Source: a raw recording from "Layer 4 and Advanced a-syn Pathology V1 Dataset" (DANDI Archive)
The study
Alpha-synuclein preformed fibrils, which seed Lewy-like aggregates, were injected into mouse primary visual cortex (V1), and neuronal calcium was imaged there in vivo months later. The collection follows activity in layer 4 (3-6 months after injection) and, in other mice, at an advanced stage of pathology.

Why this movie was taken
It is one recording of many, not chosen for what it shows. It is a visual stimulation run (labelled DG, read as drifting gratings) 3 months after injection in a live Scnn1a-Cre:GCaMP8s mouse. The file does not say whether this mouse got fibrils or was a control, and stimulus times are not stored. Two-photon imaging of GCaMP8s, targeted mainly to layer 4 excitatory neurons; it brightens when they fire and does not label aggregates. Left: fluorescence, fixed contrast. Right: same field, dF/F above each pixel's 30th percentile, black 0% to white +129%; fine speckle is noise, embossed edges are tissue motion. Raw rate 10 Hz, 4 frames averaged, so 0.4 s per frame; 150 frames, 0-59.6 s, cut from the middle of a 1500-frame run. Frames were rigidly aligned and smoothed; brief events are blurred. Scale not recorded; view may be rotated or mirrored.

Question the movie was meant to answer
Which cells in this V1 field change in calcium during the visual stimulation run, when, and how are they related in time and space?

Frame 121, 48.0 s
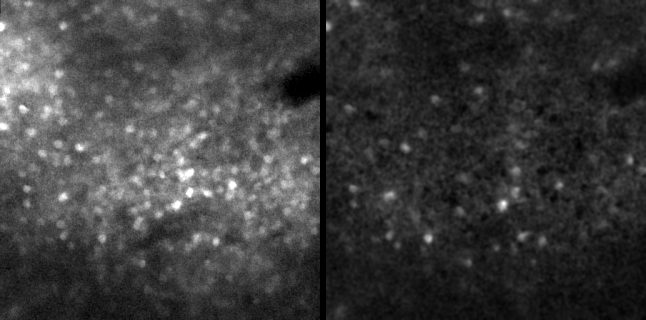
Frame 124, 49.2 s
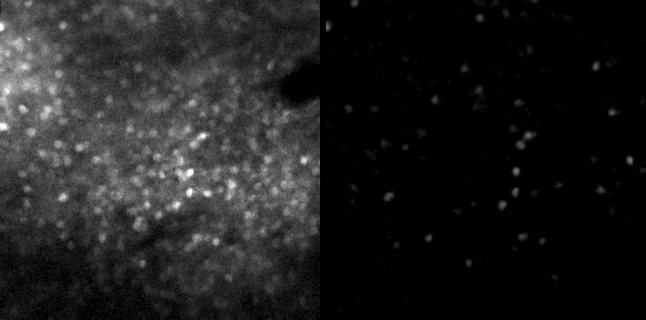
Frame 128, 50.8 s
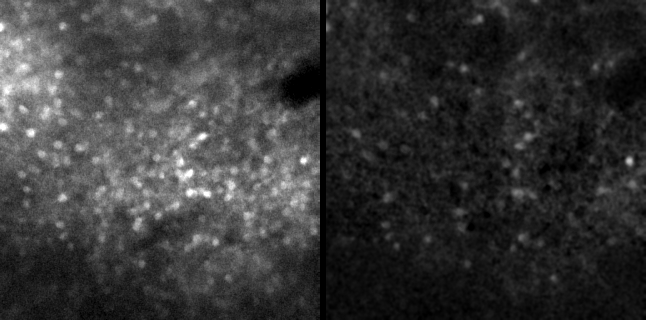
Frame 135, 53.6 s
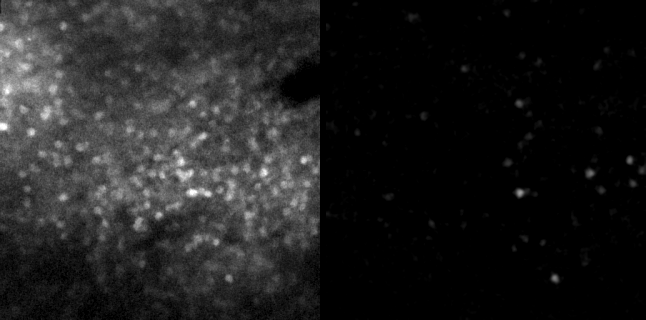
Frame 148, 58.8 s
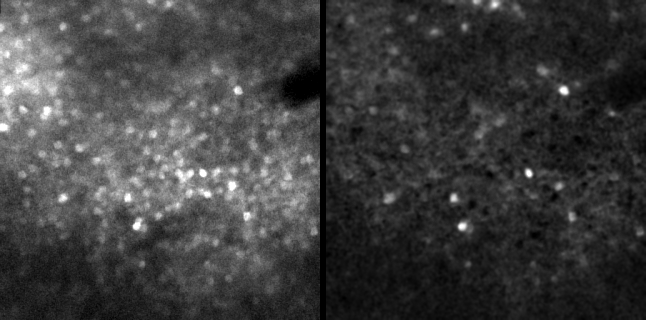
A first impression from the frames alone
A column-like file of neurons stays engaged for about 6 s, with a diffuse stripe between its cells. Seen in frames: at 49.2 s about seven active somata line up in a strip only a few cells wide, running across the band. Several of the same positions are still active at 52.4, 53.6 and 54.4 s, longer than the 48.4-50.0 s stated in the summary. At 48.0 and 50.8 s a faint broader brightening fills part of the same strip. Established: mouse V1 is usually described as salt-and-pepper for orientation, though fine radial clustering has been reported in cortex. Inference: a radial group, sharing thalamic or dendritic input, could be recruited as a unit. The alternative is chance alignment in a crowded band, selected by eye.

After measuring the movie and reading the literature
One-off file of active layer 4 neurons
Once in a one-minute clip, nine of the twelve nerve cells detected in a narrow strip of a mouse's visual cortex, and the faint tissue glow between them, were active together for about seven seconds; in the 42 seconds before, no more than three of those nine were ever active at once, so a standing column is not shown.

What could not be tested comes first. Stimulus times, behaviour, focus, plane tilt, scale and treatment are not in the files, so the cause of this event is open. The proposed meaning, a radial group recruited as a unit, came out against on the tests that could be run: before the event at most three of its nine cells were active together, strip pairs correlated no more than coactive cells elsewhere (0.272 against 0.298), and upper and lower strip neuropil were hardly coupled (0.03-0.24). Only 60 s of a 150 s run was available, so a rarely used assembly is not excluded.

What is seen is real. Around 46-54 s, nine of twelve detected cells in a narrow vertical strip are active. The alignment survives correction over every angle, position and window of the clip (P=0.015) and isotropic clustering matched for neighbours; a wider strip is only borderline (P=0.045 within its window). The tissue between the cells is also brighter than both flanks, by 5-7% at its peaks even with 8 px around each active cell removed.

It is two pulses rather than one steady state. Most lower cells peak at frames 120-123 and most upper ones at 128-132. The stripe's pulses follow whole-field brightness (r 0.75), which counts against reading their timing as purely local; yet 22 equally bright earlier frames average only 0.4% excess. The stripe is not the strongest neuropil event in the clip (12% at frames 10-11), and a stricter test did not rank it in the top six.

Could processing have made it? Four-frame averaging blurs onsets and hides any lead below 0.4 s. Choosing one minute hides repeats. The dF/F panel exaggerates contrast, but the strip was measured from the left panel, after undoing its gamma. Rigid alignment leaves under 0.5 px shift. None of these readily makes discrete cells with different onsets, though focus change could contribute to the diffuse stripe.

Two of five other movies also hold significant soma files, without a matching stripe; the combination appears in none of the five. That is one event in one mouse and supports no general claim.

The nearest paper opened, PMC5078743, reports weak minicolumn-scale clustering of tuning in mouse V1; PMC4974656 reports clustering within about 40 um. Left as new is only the one-off file with its neuropil. The source paper was not found. The useful next test is whether the same grating brings back the same file.

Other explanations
(a) Chance alignment among clustered cells, picked by eye, about 13%. For: significant soma files in 2 of 5 other movies, wider-strip P 0.045. Against: whole-clip P 0.015 and a neuropil stripe that the other movies' files lack.
(b) Fixed radial column recruited as a unit, about 4%. Against: no prior joint activity. Slightly for: over the whole field, vertical pairs at 70-120 px correlate more than horizontal ones, 0.033 against 0.004 before frame 110, which field shape could also give. Whether the strip is radial is unknown; other fields show dense islands.
(c) Retinotopic band, localised stimulus edge, or thalamic/feedback module, about 10%. For: narrow band, neuropil, small rightward drift (x about 186 to 194). Needs stimulus log and repeats.
(d) Imaging or processing artefact, about 5%. For: the stripe follows field brightness during the event (r 0.75). Against: earlier bright frames lack it, discrete cells with different onsets, shift under 0.5 px, stripe weak at the field bottom.
(e) Fibril effect: not testable.

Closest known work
Nearest opened: PMC5078743 (passages), mouse V1, weak but significant vertical and horizontal clustering of orientation preference at minicolumn scale, in only some minicolumns. Same: small aligned groups in V1. Differs: tuning in 3D; here one event in one plane, no tuning. Left as new: only a one-off file of layer 4 somata with a matching neuropil stripe.
PMC4974656 (opened, passages): tuning similarity falls with distance in a plane parallel to the surface, length constant about 38 um. Differs: no elongated file, no single-event timing.
PMC5519560 (opened, passages): neuropil responses to gratings in layer 2/3, coherent over at least 200 um. Differs: no narrow stripe in the passages read.
PMC11888233 (opened, passages): locomotion-modulated layer 2/3 clusters aligned with M2-negative interpatches. Differs: layer, no single-event file.
PMC9072422 and PMC8643497: not opened.

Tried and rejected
A check returned no output and was rerun as a check. Wide strip scan: weaker. Neuropil autocorrelation in the main movie is nearly round, so no general vertical grain. Stricter both-flanks neuropil test: stripe not in the top six. Strip neuropil against strip somata already correlates 0.78 before the event, but own-column coupling is 0.4-0.8 at most positions from x about 158 rightward, so this is ordinary local coupling or bleed-through. Cannot be run: stimulus-locked repeat, running or arousal, focus along z, radial against tangential orientation, fibril against control.

